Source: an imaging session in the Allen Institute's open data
# The same speed, eight times the signal: VIP interneurons in a mouse that fidgets, settles and quits

VIP interneurons of the visual cortex are known as cells that switch on when a mouse runs. In this session a mouse walked through most of the first half hour, and its VIP cells stayed fairly quiet. In the last quarter of the hour, after it had given up on its task, it took three short walks at the same speed. This time the same cells gave about eight times the signal. The pupil told the two kinds of walking apart: it barely widened during the early walking and opened wide during the late walks.

A second influence worked in the opposite direction. The pictures on the screen held the VIP cells down, and the cells rebounded when the pictures paused. This rebound grew over the session and outlasted the animal's interest in the task. Together the results suggest a population that is pushed up by episodes of arousal and held down by vision, and that says little about the event the mouse is rewarded for noticing.

## The cells and the experiment

VIP cells, named for the vasoactive intestinal peptide they contain, are inhibitory neurons concentrated in the upper cortical layers. Other work has shown that they inhibit somatostatin interneurons, which in turn inhibit pyramidal cells. Active VIP cells can therefore lift inhibition from the local circuit. Somatostatin cells inhibit them in return, so the two classes compete. Only the VIP side of that contest was recorded here.

The calcium indicator GCaMP6f reported the activity of 69 VIP cells in one six-month-old male mouse, about 11 times a second. Forty-nine lay in primary visual cortex (V1), at depths of 83, 150 and 221 µm. Twenty lay in the neighbouring lateromedial area (LM), at 215 and 296 µm. Five further outlines were probably second views of cells in an adjacent plane and are not counted. "Signal" below means the percentage by which fluorescence exceeds its running baseline, averaged over cells unless stated otherwise.

The head-fixed mouse stood on a disc and watched a natural image flash for a quarter of a second every three quarters of a second. Licking when the image changed earned water, and licking too early postponed the change. On 133 occasions a flash was omitted. The mouse had trained on other pictures and was seeing these eight for the third session. Five minutes of grey screen came before and after the hour-long task, and the session ended with ten repeats of a 30-second film.

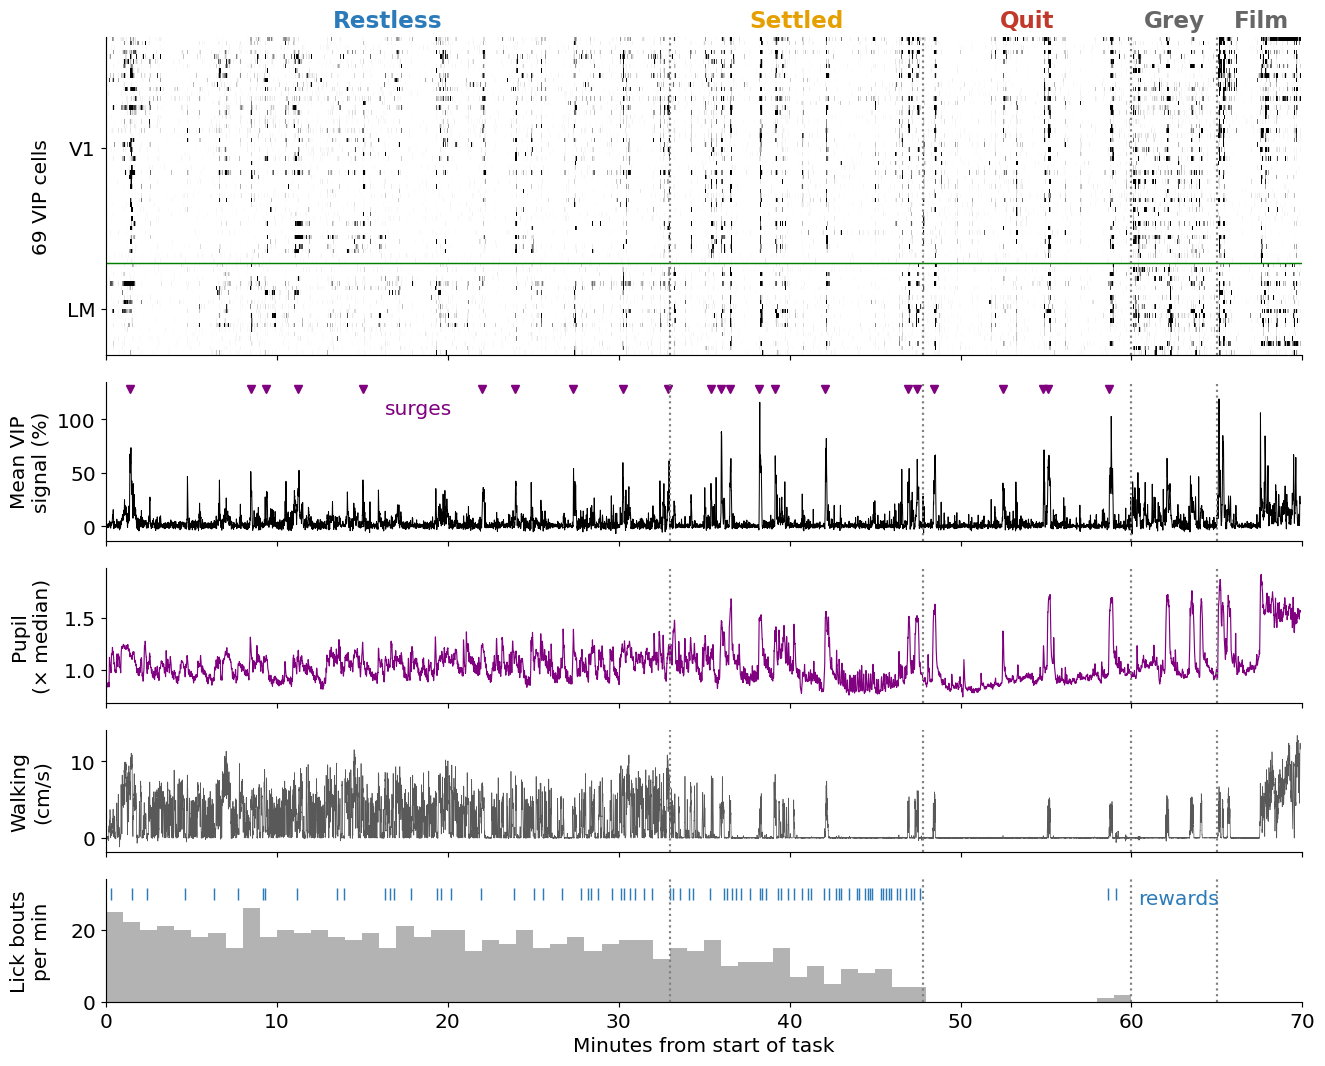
*The session from the start of the task. Each row at the top is one cell, with darker marks for more activity. Triangles mark population surges during the task.*

Behaviour fell into three phases. For 33 minutes the mouse was restless. It walked 64% of the time, began a bout of licking about every three seconds, and spoiled 576 trials by licking early. For the next 15 minutes it was settled, walking 16% of the time and catching 44 of 54 changes. Then it quit, and answered only 2 of the last 70.

## 1. Walking drives VIP cells strongly when the pupil opens with it

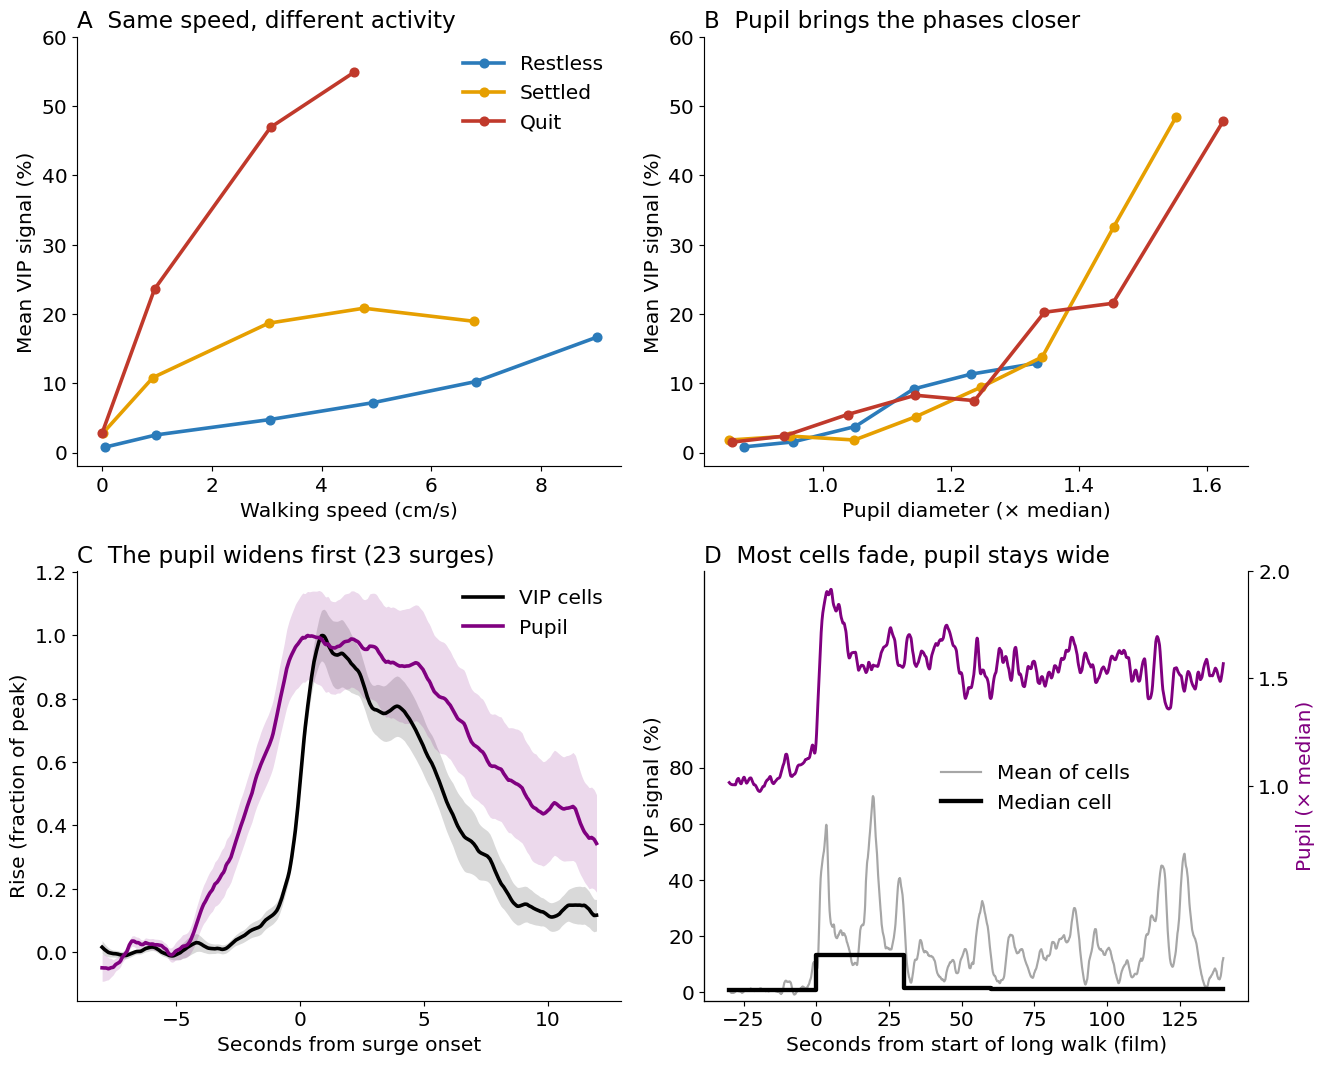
*A and B: VIP signal against walking speed and pupil diameter in the three phases. C: the average surge, with standard errors. D: one long walk during the film, with the median cell shown in steps of up to 30 seconds.*

During walking at 2 to 6 cm/s, the VIP signal averaged 6% in the restless phase, 20% in the settled phase and 50% after the mouse quit. Mean speeds were nearly identical, at 4.0, 3.7 and 3.7 cm/s. Pupil diameter was 1.06, 1.32 and 1.63 times its median for the task. The last phase supplies only three walks and 21 seconds at this speed, but the trend was broad. The median cell went from 2.4% to 16%. Walking raised activity more after minute 33 than before it in 58 of the 69 cells, in both areas.

Plotted against the pupil, the three phases fall close to one curve, which steepens above about 1.3 times the median diameter. On held-out stretches of the task, the pupil predicted 42% of the variance in the population signal. Speed predicted 11%, and the two together 47%. Speed still mattered: within the restless phase, where the pupil varied less, each predicted about 17%. Nor did the pupil fix the size of the response. Three walks in front of the grey screen after the task, with an equally wide pupil, gave only a half to three-quarters as much as the late walks.

The cells do not seem simply to have become more responsive with time. Walking with a pupil of 1.2 to 1.3 times the median gave a signal of about 10% both early and late, although the widest pupils occurred only late. Brain movement is also an unlikely cause, since early walking with equally large tissue shifts gave only 7%. During the three late walks, raw fluorescence rose by about 53% in the cell bodies and 5% in the surrounding tissue.

The probable mechanism is neuromodulation. Sustained pupil dilation accompanies activity in the cortex's cholinergic axons, and rapid dilation accompanies activity in its noradrenergic axons (Reimer and colleagues, 2016). Stimulating the cholinergic basal forebrain excites VIP cells (Alitto and Dan, 2013). A reasonable guess is that habitual stepping between licks recruits little of this input, whereas getting up after a long rest recruits a great deal. The late walks may also have involved postural movements that the disc cannot reveal.

## 2. A third of VIP activity comes in rare surges that follow the eye

Twenty-three times during the task, the population signal exceeded 25% for at least two seconds. These surges lasted a median of 5.8 seconds. They filled 4% of the hour but held 35% of all the firing inferred from the calcium signal. Sixty-four of the 69 cells took part, including all 20 in LM, although ten cells supplied nearly two-thirds of the rise. Two surges occurred with the disc stationary, so stepping was not required.

The eye usually moved first. Seventeen of the 23 surges began within five seconds after a rapid gaze shift. About three would be expected at random times, but about 11 at moments with a similar pupil and speed, so the shifts largely mark the same aroused state. Only 17% of 117 shifts were followed by a surge. In the 18 surges with a clear dilation, the pupil reached half its rise before the VIP cells did, by a median of 2.5 seconds. The cells then came on within a second or two of one another, in no clearly repeatable order.

Picking out surges favours long delays. Around all 46 large dilations the cells trailed the pupil by about one second, and across the whole task the two matched best with almost no delay. Any lag is surprising, because the pupil is a slow muscle-driven signal that itself trails cholinergic and noradrenergic activity by half a second to a second (Reimer and colleagues, 2016). The surge therefore looks like a late consequence of arousal.

One possibility is that the circuit has a tipping point. Arousal would build until VIP cells overcome the somatostatin cells, at which point their own inhibition falls away. A simpler possibility is that the indicator reveals mainly high firing rates and hides the start of a gradual rise.

## 3. Most cells fade during a long walk, while a third follow the film

Halfway through the film, the mouse began a walk that filled the remaining 150 seconds. The median cell's signal was 13% over the first 30 seconds and only 1.5% over the next 90. Sixty-five of the 69 cells declined. A few stayed very active, so the population mean only halved, from 30% to 14%. Meanwhile the mouse sped up from 4.3 to 6.7 cm/s and its pupil narrowed only slightly, from 1.66 to 1.57 times the median. Both periods covered the whole film, so scene content does not explain the fall.

VIP cells are therefore not a simple gauge of pupil size. Most responded more to entering the aroused state than to remaining in it. The state nevertheless changed how they responded to vision. Twenty-five cells followed the film reproducibly over three repeats during walking, against six over three repeats at rest, when the population was nearly silent.

Adaptation of the arousal input could produce the fading, while a remaining depolarisation lets visual input reach threshold. That is a guess from a single long walk. It might also help explain why half an hour of frequent early walking achieved so little.

## 4. Images suppress the cells, and the rebound grows over half an hour

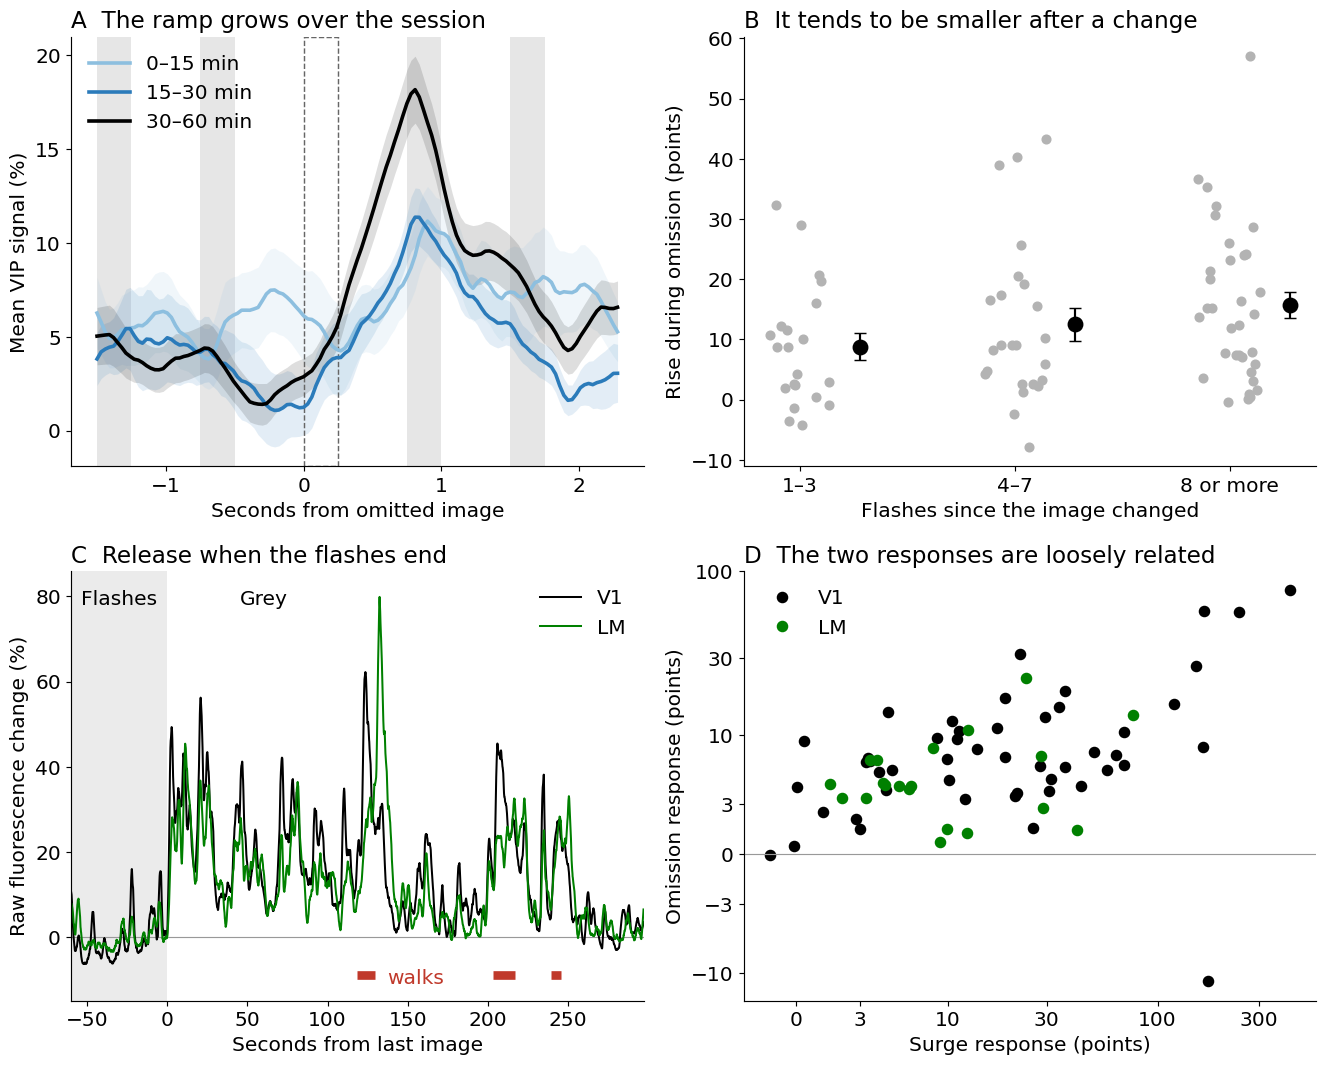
*A: the response to an omitted image (dashed box); grey bars are images. B: single omissions after minute 33, with means and standard errors. C: fluorescence after the task, relative to its last 45 seconds. D: each cell's omission and surge responses, on compressed axes.*

Earlier work found that novel images excite VIP cells. Familiar images suppress them, and their activity then ramps up between flashes and through omissions (Garrett and colleagues, 2020). By this third session with the pictures, the cells were following the familiar pattern. Repeated flashes without licking suppressed 50 cells and excited one. Inferred firing during an image fell to 57% of its level in the preceding grey in V1, and to 30% in LM.

Omissions raised the signal in 59 cells and lowered it in none. The ramp reached half height 0.45 seconds after the image was due and peaked at 0.83 seconds, just after the next image arrived. Its timing did not differ reliably between deep and superficial V1 cells.

The pattern was weak at the start of the session. The omission ramp rose by 1.5 percentage points in the first 15 minutes, 7.6 in the next 15, and 13.2 in the last half hour. It grew in 67 of the 69 cells. Suppression by images deepened too: firing during a flash was 87% of the grey level in the first 15 minutes and about half or less afterwards.

The growth held when the same pictures were compared, and when only omissions during restless walking were considered. Resting fluorescence changed by just 4%. Part of the effect does come from a higher starting level before the early omissions. Measured against neighbouring ordinary flashes, the ramp grew from about 3 points, barely distinguishable from none, to about 11.

Quitting made little difference. The ramp was 14 points in the settled phase and 12 afterwards, well within trial-to-trial variation. It does not depend on the mouse working for water.

A likely source of the suppression is image-driven inhibition from somatostatin cells, which prefer the high contrasts that suppress VIP cells (Millman and colleagues, 2020). The growth could mean that recently learned images must regain some of their familiarity each day. Declining thirst or restlessness would fit as well, and one session cannot separate these explanations.

## 5. The ramp behaves like release from suppression

Two further observations bear on what the ramp means. First, an image change briefly set it back. With the mouse still and not licking, the signal at the end of the grey gaps after the first two flashes of a new image was 1.9%, against 3.3% after later repeats. This difference held over 70 image sequences (p = 0.03), and 57 cells shared its direction. Omission ramps showed a similar, noisier trend. They rose 8.7 points within three flashes of a change and 15.8 points after eight or more (p = 0.03 for the trend, or 0.1 without trials near licking).

Second, the end of the task supplied one endless omission. The ramp continued well past the time at which an image would have cut it off, and reached 56% after 2.3 seconds. The signal averaged 19% over the first 15 seconds, against 2% in the preceding minute. During those 15 seconds the mouse stood still and its pupil remained small, so VIP cells can become very active with no outward sign of arousal.

The cells went on firing in irregular waves for at least two minutes. In the second minute, with the mouse still at rest, raw fluorescence remained 17% above its level during the last flashes. By the end of the five minutes it was nearly back. A grey screen alone does not keep the cells active, and in the four minutes of grey just before the task their signal averaged only 4%.

Both observations fit a rebound from inhibition. A fresh image would drive the inhibitory pathway harder than an adapted one and leave a longer shadow. Removing the images altogether would let the VIP cells escape until the circuit readjusts. Electrical recordings in this task likewise show visual cortical firing ramping smoothly through an omission, with no distinct response at the expected moment (Nitzan and Buzsáki, 2025). A growing expectation of the next change could also enlarge the ramp, although the mouse had stopped responding during much of this period.

## 6. Cells weight arousal and omission differently

Most cells responded to both surges and omissions, but in different proportions. Each response was stable: the ranking of cells agreed between alternate events with a correlation of about 0.75, for surges and omissions alike. The two rankings agreed with each other only moderately, with a correlation of 0.42. Cells that surged strongly thus tended to ramp strongly too, partly because some cells give large signals to everything, but there were many exceptions.

The cells formed a broad spread with no clean division, and V1 and LM overlapped. Surges and ramps may therefore reach the population through inputs whose weights vary partly independently from cell to cell. Those weights could reflect molecular subtypes of VIP cell or differences in local wiring. The recording identifies neither.

## 7. The population reports a missing image better than a changed one

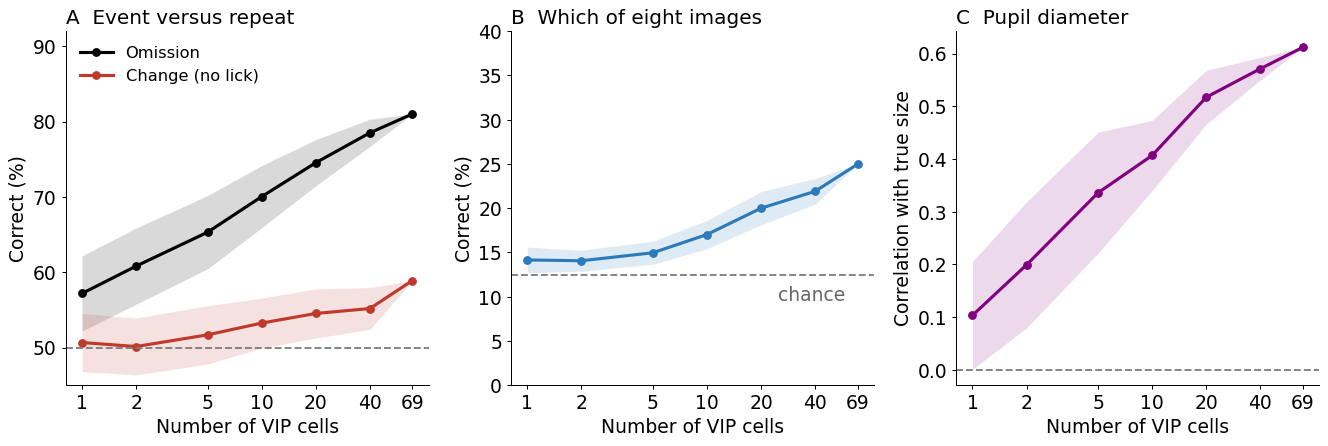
*Readout on held-out data from randomly chosen groups of cells. Shading shows variation between groups, and dashed lines show chance.*

Ten cells distinguished a single omission from an ordinary flash with 70% accuracy, and all 69 reached 81%, where chance is 50%. The same numbers of cells tracked pupil diameter with correlations of 0.41 and 0.61. Picture identity was much weaker: all 69 cells identified the image on 25% of flashes, against a chance level of 12.5%. Image changes that drew no lick were recognised with only 59% accuracy, just beyond the 55% that shuffled data could reach.

Forty-one cells did show a small rise at image changes when all trials were pooled. At most two did so across the 70 changes that the mouse missed while standing still. The rise on successful trials was larger than that at unrewarded licks, but had much the same pattern across cells (correlation 0.82). Licking also shifted the brain by about 4 µm. Much of this apparent change response may therefore reflect the act of licking, including movement artefact.

Water drew little prompt response. A brief rise of 2.6 points coincided with the image change and the first licks. From half a second to four seconds after the 81 rewards, no cell was reliably above its earlier level, although the pupil widened by about 9%. This contrasts with the rapid, widespread VIP response to reward reported during early learning of an auditory task (Szadai and colleagues, 2022). A plausible reason is that reward was no surprise to this well-trained mouse.

The cells did rise later, by about 3 points four to eight seconds after a reward. Eight of the 23 surges began within six seconds after one, against about three by chance. The mouse often resumed walking at this point, so the delayed rise may reflect renewed movement and arousal more than the water itself.

## What this suggests about the circuit

In this one animal, VIP cells in two visual areas were most active early in episodes of strong arousal and when visual stimulation was withdrawn. Their response to walking varied eightfold with the animal's state, and their response to a missing image grew severalfold within the hour. If their output lifts inhibition as it does in other experiments, the cortex would become more excitable when the mouse rouses itself and when the scene goes blank. Testing that would require recording somatostatin and pyramidal cells alongside them.

